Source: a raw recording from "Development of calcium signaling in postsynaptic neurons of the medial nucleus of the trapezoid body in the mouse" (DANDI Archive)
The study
The medial nucleus of the trapezoid body (MNTB) is an auditory brainstem relay of glycinergic neurons, each driven by a giant glutamatergic synapse, the calyx of Held. The authors image calcium in brainstem slices from mice aged one day to three weeks, spanning hearing onset at about day 12, during receptor agonists or trains of electrical stimuli.

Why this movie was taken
It is one of many recordings in the collection, not chosen for what it shows, and may be uneventful. Slice from a male mouse, postnatal day 14 (a copy is filed as day 7), electrically stimulated at 100 Hz; stimulus times are not stored. Widefield GCaMP fluorescence, brighter when calcium rises. Left: fluorescence, fixed contrast, not corrected for bleaching. Right: dF/F against each pixel's running 40 s median after removing a linear trend (black -1.6%, dark grey none, white +4.8%), so slow changes are suppressed. There, paired light and dark edges suggest tissue movement; horizontal bands or uniform shifts may be optical. The clip runs 0 to 192.1 s in 97 frames, about 2 s apart: every second frame of raw frames 31-223 of 240, binned 4x4. Motion is not corrected. No scale; no structures labelled.

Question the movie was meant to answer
Does calcium in MNTB cells change during 100 Hz stimulation at this age, and if so where and for how long?

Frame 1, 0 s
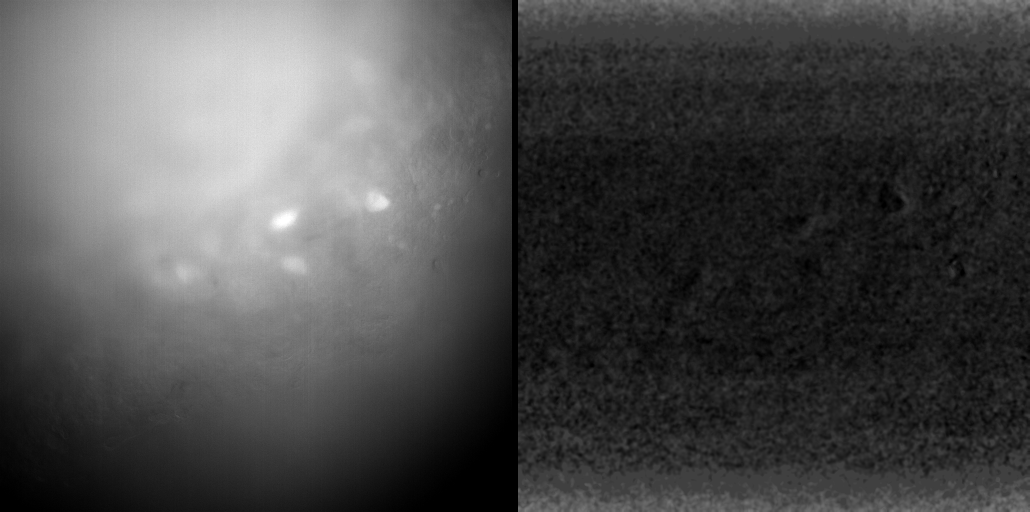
This slice holds neurons of the MNTB, the glycinergic relay that turns excitation from the opposite cochlear nucleus into precisely timed inhibition. From other work, each principal neuron receives one calyx of Held, whose glutamate opens AMPA and NMDA receptors on the cell body and drives spikes. Calcium can then enter through NMDA receptors and voltage-gated channels, be amplified by internal stores, and be cleared by buffers, pumps and mitochondria. A 100 Hz train tests whether entry outruns clearance. At day 14, just after hearing onset, faster and briefer synaptic currents and stronger buffering may keep the rise small; at day 7, the age on the filed copy, a larger one would be plausible.

For now the cells appear to be at rest. Four or so compact GCaMP-bright profiles, probably cell bodies, lie along the edge of a broad glow that is likely out-of-focus labelled tissue. Their brightness could reflect strong expression, high resting calcium or poor health, so it does not show activity. No cell body fills with signal in dF/F; the paired edges beside one bright cell suggest slight tissue movement, and the full-width bands are optical. Whether stimulation has begun is unknown.

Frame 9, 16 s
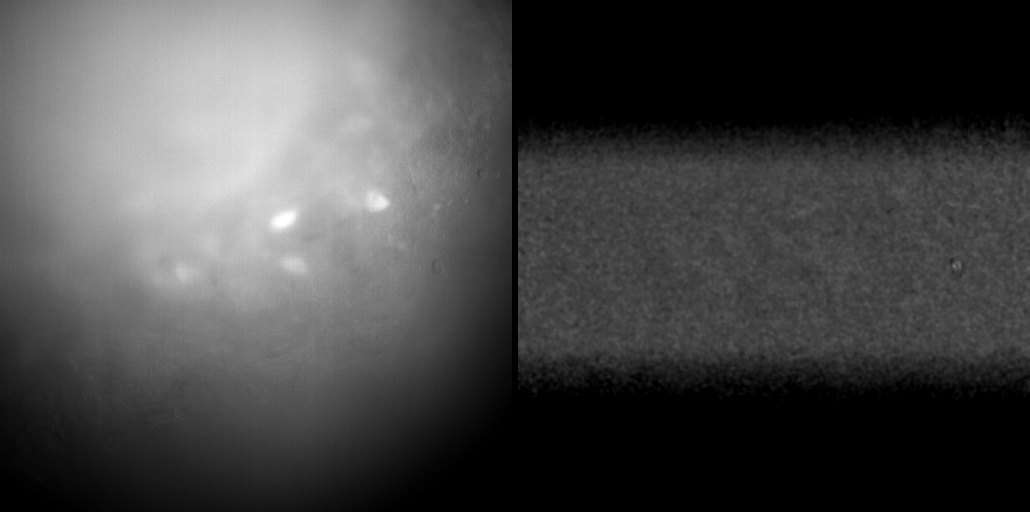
The MNTB cells stay at rest as far as GCaMP can show: over these 16 s none of the bright cell bodies fills with signal in dF/F, so there is no sign of calcium entry outrunning clearance. What changes is the position of the tissue. From 2 to 10 s, paired light and dark edges flank the two brightest cells, and at 6 to 12 s they also mark fine texture in the neighbouring tissue. A calcium rise would brighten a whole soma, so a small shared shift fits better; the cells move by little more than 1% of a cell length along their row, and by 14 to 16 s the edges have almost gone.

The middle of the field also brightens by about 1.4% over this interval. The gain scales with how bright each region already is, in cells and background alike, so the lamp is probably settling; neurons loading calcium would gain more than their surroundings. Full-width bands come and go in the same indifferent way and could hide a weak rise. Stimulation may not have begun, these cells may not be driven by the stimulated fibres, or brief, well-buffered transients may fall between frames 2 s apart.

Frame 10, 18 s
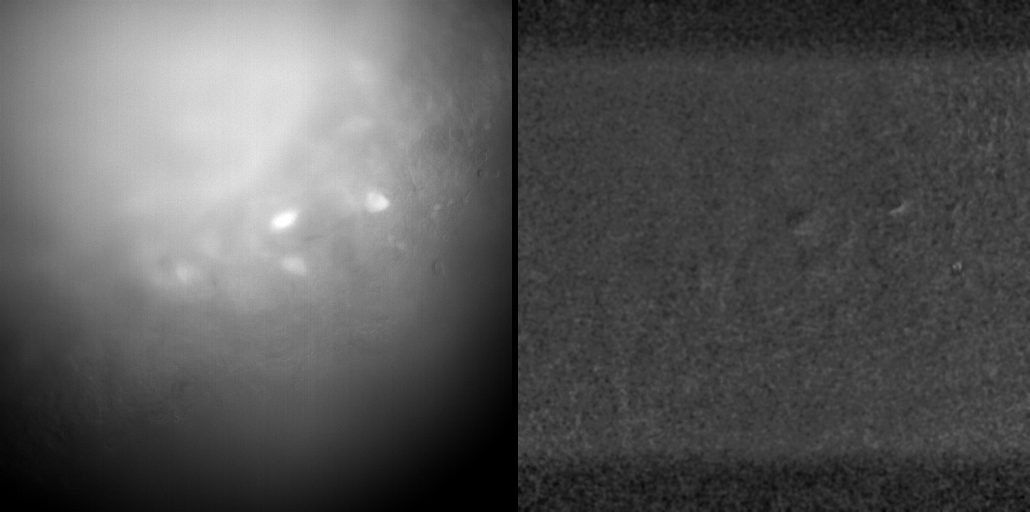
The MNTB neurons still show no calcium rise; what changed between 16 and 18 s is the position of the tissue. In dF/F, a thin light crescent now lies along one border of the bright cell nearest the textured tissue, and the brightest cell has a faint dark patch on one side and a light one on the other. Calcium entering through NMDA receptors or voltage-gated channels would spread through the cytoplasm and brighten the whole soma. One-sided edges on two cells, appearing together with renewed fine texture in the neighbouring tissue, fit a small shared shift better, perhaps from bath flow or slow relaxation of the slice.

My earlier suggestion that the slice was settling now looks premature, because the edges have returned. The dimmer cell bodies show no distinct signal. The dark bands have retreated toward the field margins, leaving all the bright cells clear of them, so a strong somatic response at this moment should have been visible.

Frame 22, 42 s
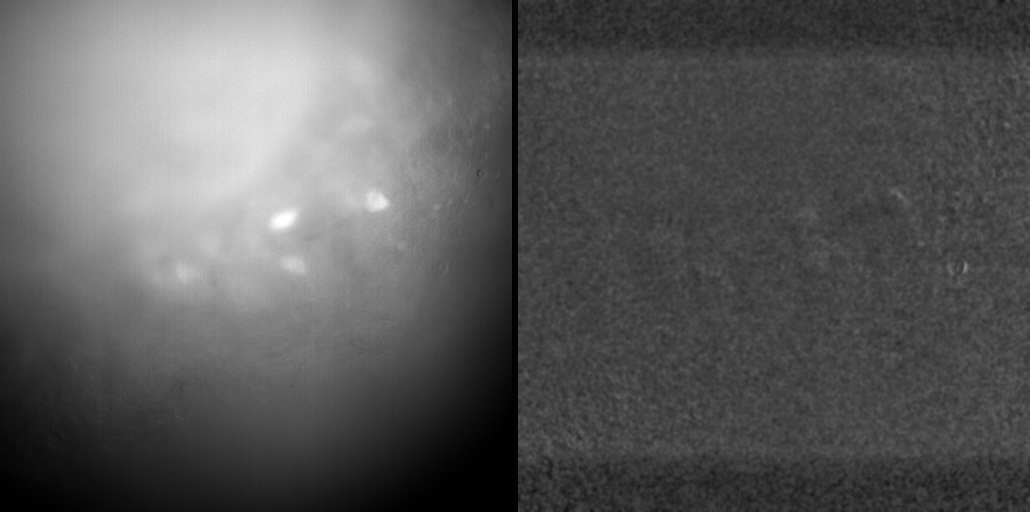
The MNTB neurons still show no calcium response, while the slice is displaced twice and returns. The dF/F edges vanish by 22 s. At 28 s all the bright cells and the surrounding fine texture jump together, away from the broad glow, by about 3% of a cell length. They fall back by 30 s, and at 32 s they jump along the row of cells toward its dim far end by a similar distance. The light and dark borders therefore swing round from one jump to the next, then fade to faint traces by 38 to 42 s as the slice settles close to where it was. Calcium entry should brighten each soma from within, and cells responding separately would have no reason to share one direction. Abrupt mechanical disturbance explains both jumps, possibly from bath flow.

This back-and-forth makes the slow relaxation I suggested earlier less likely as the sole cause. The raw fluorescence of the cells also shows no sustained rise beyond their surroundings, which matters because the running median could hide a long plateau. Small or brief transients remain possible, so this cannot separate strong calcium clearance from absent stimulation or undriven cells.

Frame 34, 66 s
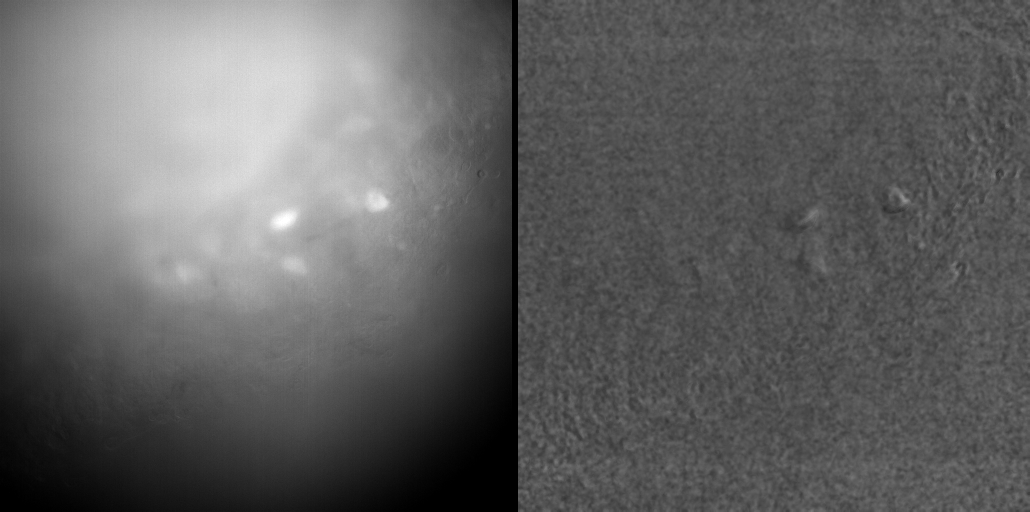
The MNTB neurons still show no calcium rise that can be separated from movement. At 52 s the slice jumps, by about 3% of a cell length: all the sharp somata gain opposed light and dark borders in the same direction, and fine texture stands out at both ends of the cell group. Most of this displacement reverses by 54 s. The brightest cell keeps a light and a dark flank to 58 s, nearly loses them by 62 s, and at 66 s shows a differently oriented pair. The cell nearest the textured tissue then has a light crescent beside a dark patch, while the dimmer cell below the brightest gains a faint light streak. That streak appears along with the other cells' edges and renewed texture, so a shared shift is more likely than a small rise.

Between 50 and 54 s the whole field also loses about 1.4% of its fluorescence, in proportion to local brightness and including areas without visible cells. Most of that loss remains at 62 s; the apparent recovery in dF/F comes largely from the running median adopting the lower level. Calcium leaving neurons would not dim such areas alike, so the illumination or light path probably changed. A strong somatic rise should still stand out against it.

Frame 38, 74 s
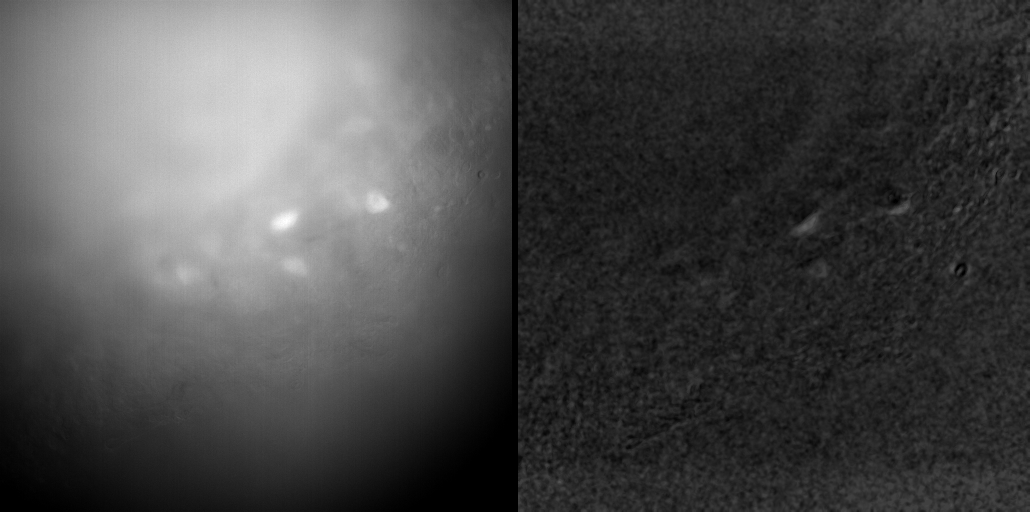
The slice is jolted rather than the MNTB neurons responding: at 70 s the largest movement so far displaces all the visible cells together, by about 5% of a cell length. Each bright soma turns dark on the side facing the broad glow and light on the opposite side. The glow's own border brightens faintly, and fine texture sharpens across the unlabelled-looking tissue. Cells, glow and texture all fit one shift away from the glow, and neither the glow nor the dim tissue gains fluorescence as a whole. Calcium entry would fill somata without displacing the surrounding texture. The cause could be bath flow or a mechanical disturbance; a link to stimulation is possible but untestable here.

By 74 s the slice has gone back only part of the way and still sits more than half its displacement away from the glow, so the edges are fading partly because the tissue is staying in a new position. From 72 s the whole field dims, by about 1.5% from its level at 68 s and in proportion to local brightness, again probably optically. The brightest cell keeps a light patch with little dark counterpart, but the patch lies on the side lit by the jolt, favouring persistent displacement over a response.

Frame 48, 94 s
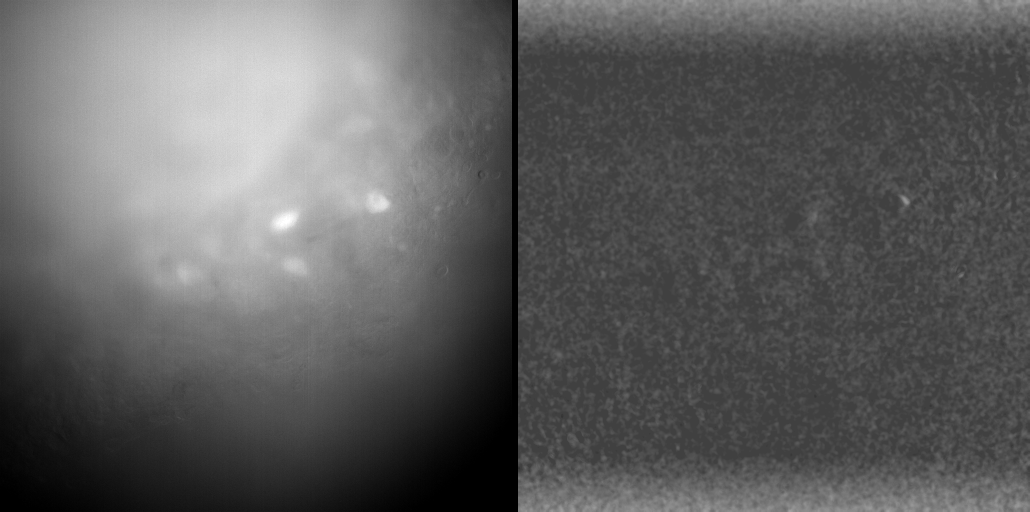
The MNTB neurons still show no calcium rise, and the slice has become much steadier since the jolt. From 78 to 84 s the whole field sinks to about 1% or more below its running median, the deepest dip so far. It recovers by 88 to 90 s and is slightly above the median in places by 94 s. Calcium clearance would lower GCaMP signal mainly in labelled cells, whereas this dip covers tissue without visible cells and full-width margins alike, so fluctuating illumination or detection is more likely.

Through the dip, the cell bodies keep only faint partial edges. A strong somatic response should still have stood out from its surroundings, though a small one could be lost below the display's dark limit. At 90 to 94 s the two brightest cells have light patches on the same flank, away from the broad glow, without filling. That shared side fits a slight residual shift better than calcium entry. The earlier light patch on the brightest cell did not persist, which further weakens the case for a response there.

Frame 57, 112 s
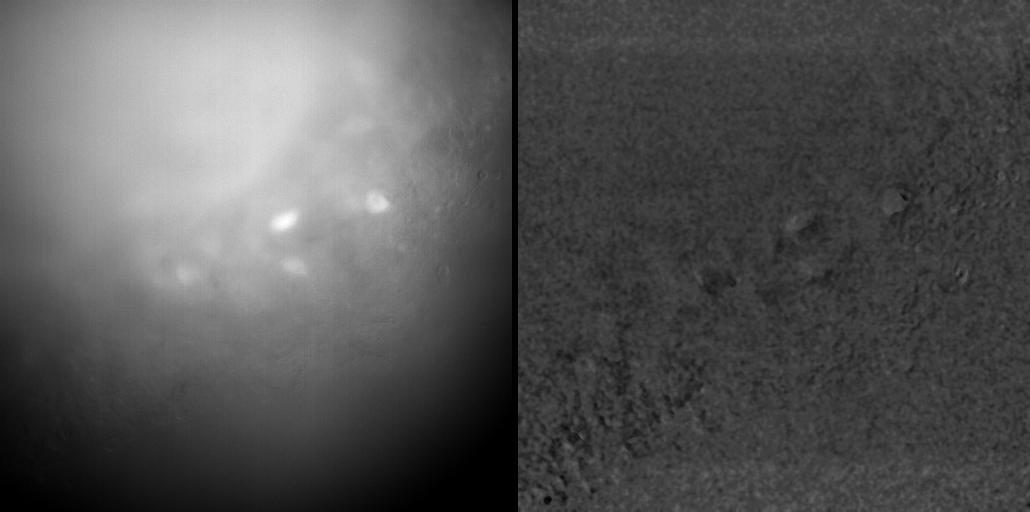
The slice moves again, and this makes the MNTB neurons harder to read. Until 102 s the tissue stays steady; at 104 s it steps by about 2% of a cell length, and fine texture appears on both sides of the cell group. By 112 s the texture has turned into dark mottling in the dim tissue farthest from the bright cells. The texture is no crisper in the raw fluorescence than before, so a sideways step is enough to explain it and a change of depth is not required.

The two brightest somata now look faintly light over much of their area, the nearest thing to filling so far. The lightening is about 0.3% beyond their surroundings, has dark borders, and develops alongside the moving texture, while a dark patch forms beside the dimmest cell. Once the step is allowed for, the somata follow the tissue around them and dip with it by about 0.9% between 110 and 112 s. A calcium rise is therefore unlikely. The movement has no clear cause here.

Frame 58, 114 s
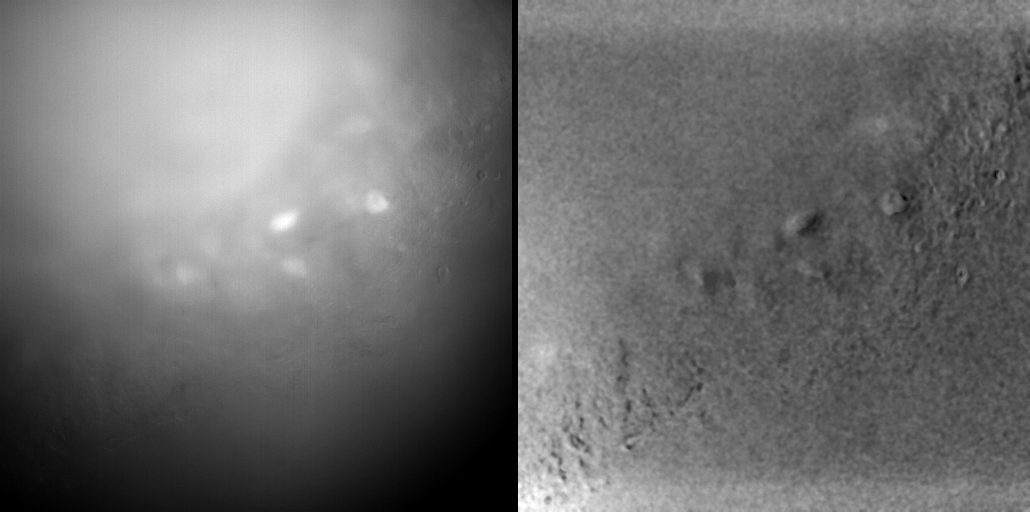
The tissue now shows the first change that looks like a stimulus-evoked calcium response, though the sharp MNTB somata do not lead it. Within 2 s the fluorescence rises across much of the field, steeply graded: strongest along the edge at the dim far end of the cell group, weaker in the broad glow, and weakest in the tissue on the opposite side. Earlier lamp-like changes scaled with local brightness, and this one does not, so a light fluctuation explains it poorly. The tissue has barely shifted since 112 s, so movement explains it poorly too. Two blurred profiles brighten in place beyond their surroundings: one beyond the cell nearest the textured tissue, and one at the far end. They are probably deeper somata.

In recordings from other slices given trains, at days 7 and 14, an edge-weighted rise of this kind recurs about every 60 s, together with tissue movement. A train probably began here, with calcium entering fibres, glia, neuropil or deeper cells nearest the electrode; in brain slices GCaMP-type signals weaken with distance from the stimulation site (PMC7935943). The electrode's place and the stimulus time are not shown, and activity-linked tissue autofluorescence could contribute. The three brightest sharp somata rise no more than unlabelled-looking tissue, so their light and dark sides still report displacement.

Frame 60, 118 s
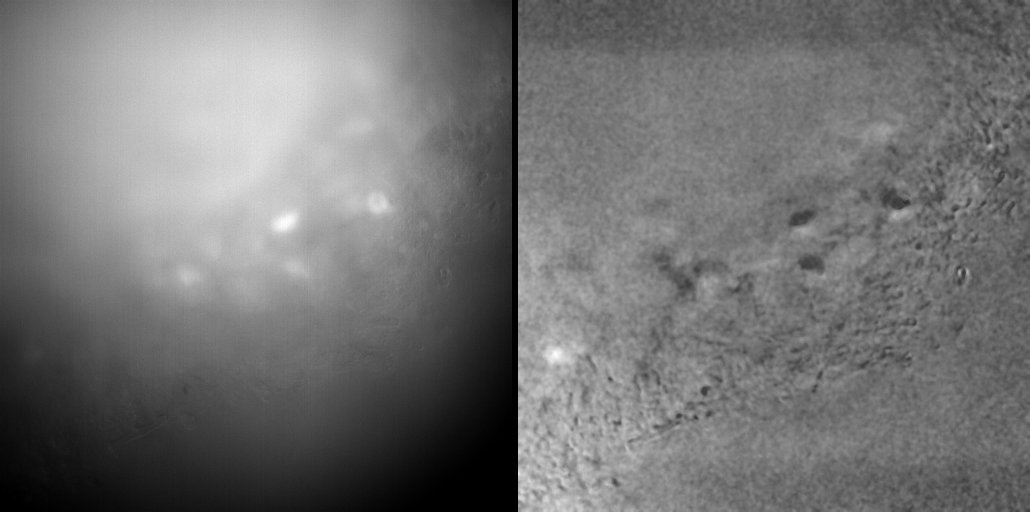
The probable evoked response continues, and the slice is jolted within it. The graded rise near the far-end edge holds through 116 and 118 s. The blurred profile beyond the cell nearest the textured tissue peaks at 116 s, about 1% above its surroundings, and has lost more than half of that by 118 s. The far-end profile is still climbing at 118 s. Neither has a clear dark partner, and both were present as faint blurred spots before they brightened, so calcium entering two deeper somata or patches of neuropil is now the better reading. Their different timing argues against one shared optical cause, although a focus change could alter their size. Part of the further brightening across the centre of the field may be optical.

The jolt comes between 114 and 116 s, after the rise began. The sharp somata move about 4% of a cell length away from the glow and the far-end tissue about twice as far, so the tissue is deforming rather than sliding as a block. Activity-driven swelling of neurons and glia is known in stimulated slices (PMC3585794) and could contribute; an electrode or bath disturbance is an alternative. The three brightest sharp somata darken on the side facing the glow, lighten opposite and lose contrast, as displacement with refocusing would cause; they show no net rise of their own.

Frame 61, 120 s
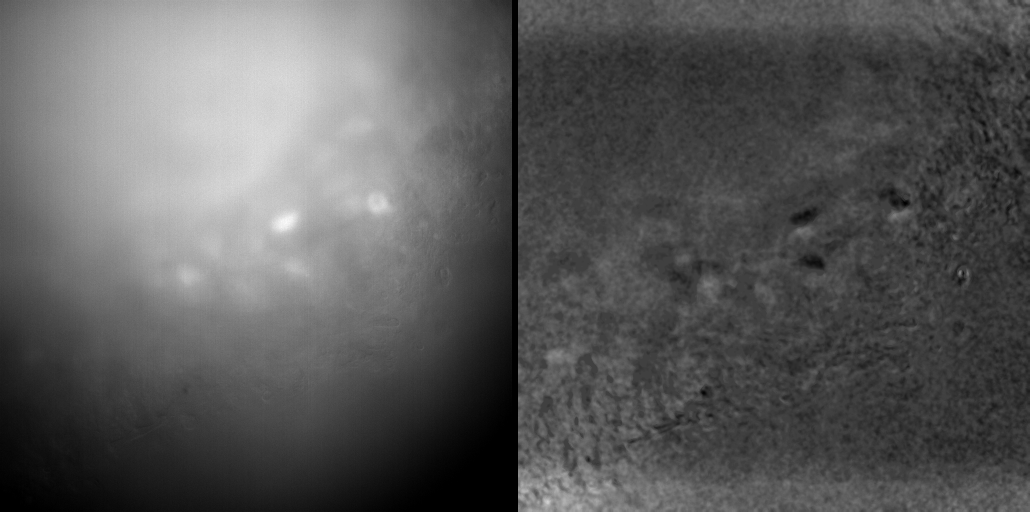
The probable evoked response is now decaying. Between 118 and 120 s the blurred far-end spot falls from the brightest feature in dF/F to less than half its excess over its surroundings, and the profile beyond the cell nearest the textured tissue keeps only a faint trace. The extra brightness along the far-end edge shrinks as well, leaving it only slightly above the level it had before the rise. The whole field drops at the same time, mostly in proportion to local brightness and so probably optically, but the spots lose contrast even with their immediate surroundings, which a shared dimming cannot explain.

A signal that lasts several seconds and then fades fits calcium being cleared from deeper somata, fibres or neuropil, slowed by GCaMP's own decay. Refocusing is a weaker rival than before, because the tissue hardly moves between 118 and 120 s, although the fine texture softens slightly. The sharply visible MNTB somata still show no filling: three keep dark sides toward the glow, and two still have clear light borders opposite, so the displacement persists.

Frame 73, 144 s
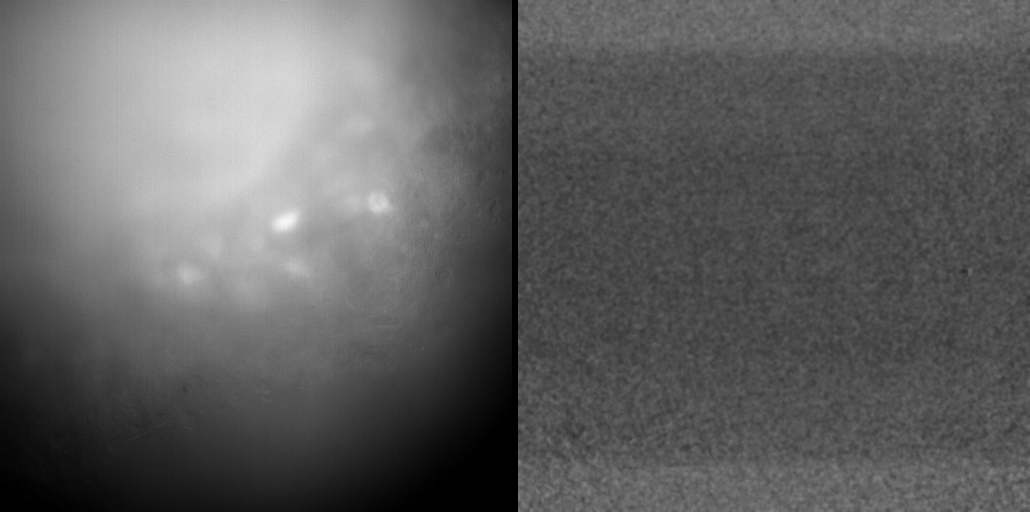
The sharp MNTB neurons show no calcium response while the slice becomes still and the probable evoked signal disappears. The blurred far-end spot has no distinct signal by 124 s and does not recur, so the whole response lasted under about 10 s. From 120 to 128 s, three somata keep dark patches on the side facing the glow; these weaken by 132 s and are essentially gone by 136 to 144 s, along with the fine texture. The dF/F is then almost featureless, so a strong, lasting somatic response should be easy to see.

The slice has not moved back. In raw fluorescence the cells stay close to where they were at 120 s, creeping by only 2 to 3% of a cell length, and the neighbouring texture remains as crisp, so the edges fade because the running median absorbs a new position. The three brightest sharp somata also stay roughly 2 to 3% dimmer against their surroundings than before the jolt. That drop came with the displacement and lasts, so it fits a new focal depth better than calcium falling below rest. Brief or weak somatic transients and undriven cells remain possible.

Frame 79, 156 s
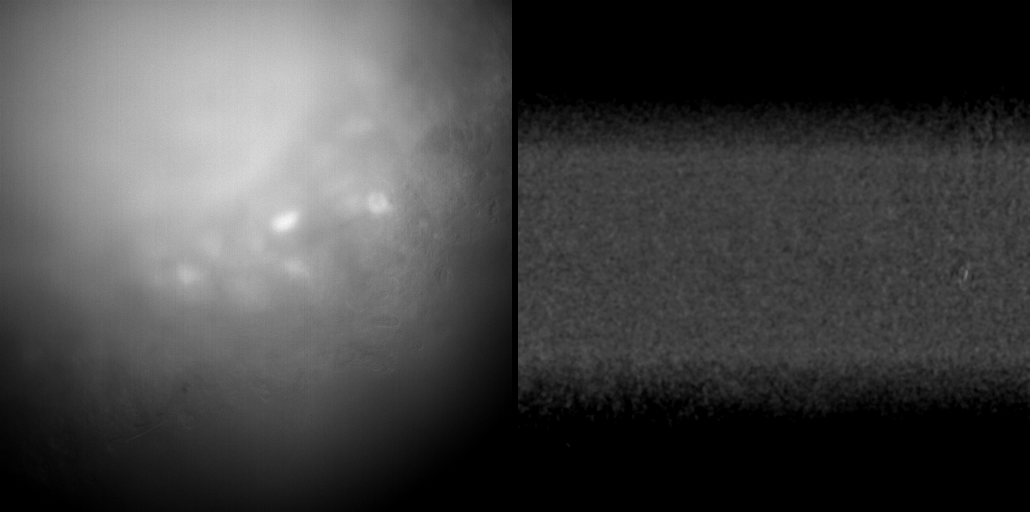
The MNTB neurons remain quiet through one of the steadiest stretches so far. From 144 to 156 s none of the sharply visible somata fills with signal or even shows a paired edge in dF/F, and their raw fluorescence holds steady against the tissue around them to well under 1%. With movement no longer masking the cells, a strong, lasting calcium load in these somata should have been easy to see. Transients that are weak, or brief enough to fall between frames, are still possible, and nothing here shows whether a train was running.

The tissue is creeping slowly back along the row of cells, by about 2% of a cell length at the somata and somewhat more at the dim far end, where fine texture and a thin, fibre-like line recur from 146 to 154 s. The larger movement at the far end, which was also displaced most by the jolt, supports local deformation that is gradually relaxing. At 156 s both full-width margins drop by more than 1.6%, an abrupt optical change that hides any response there but leaves the bright cells readable.

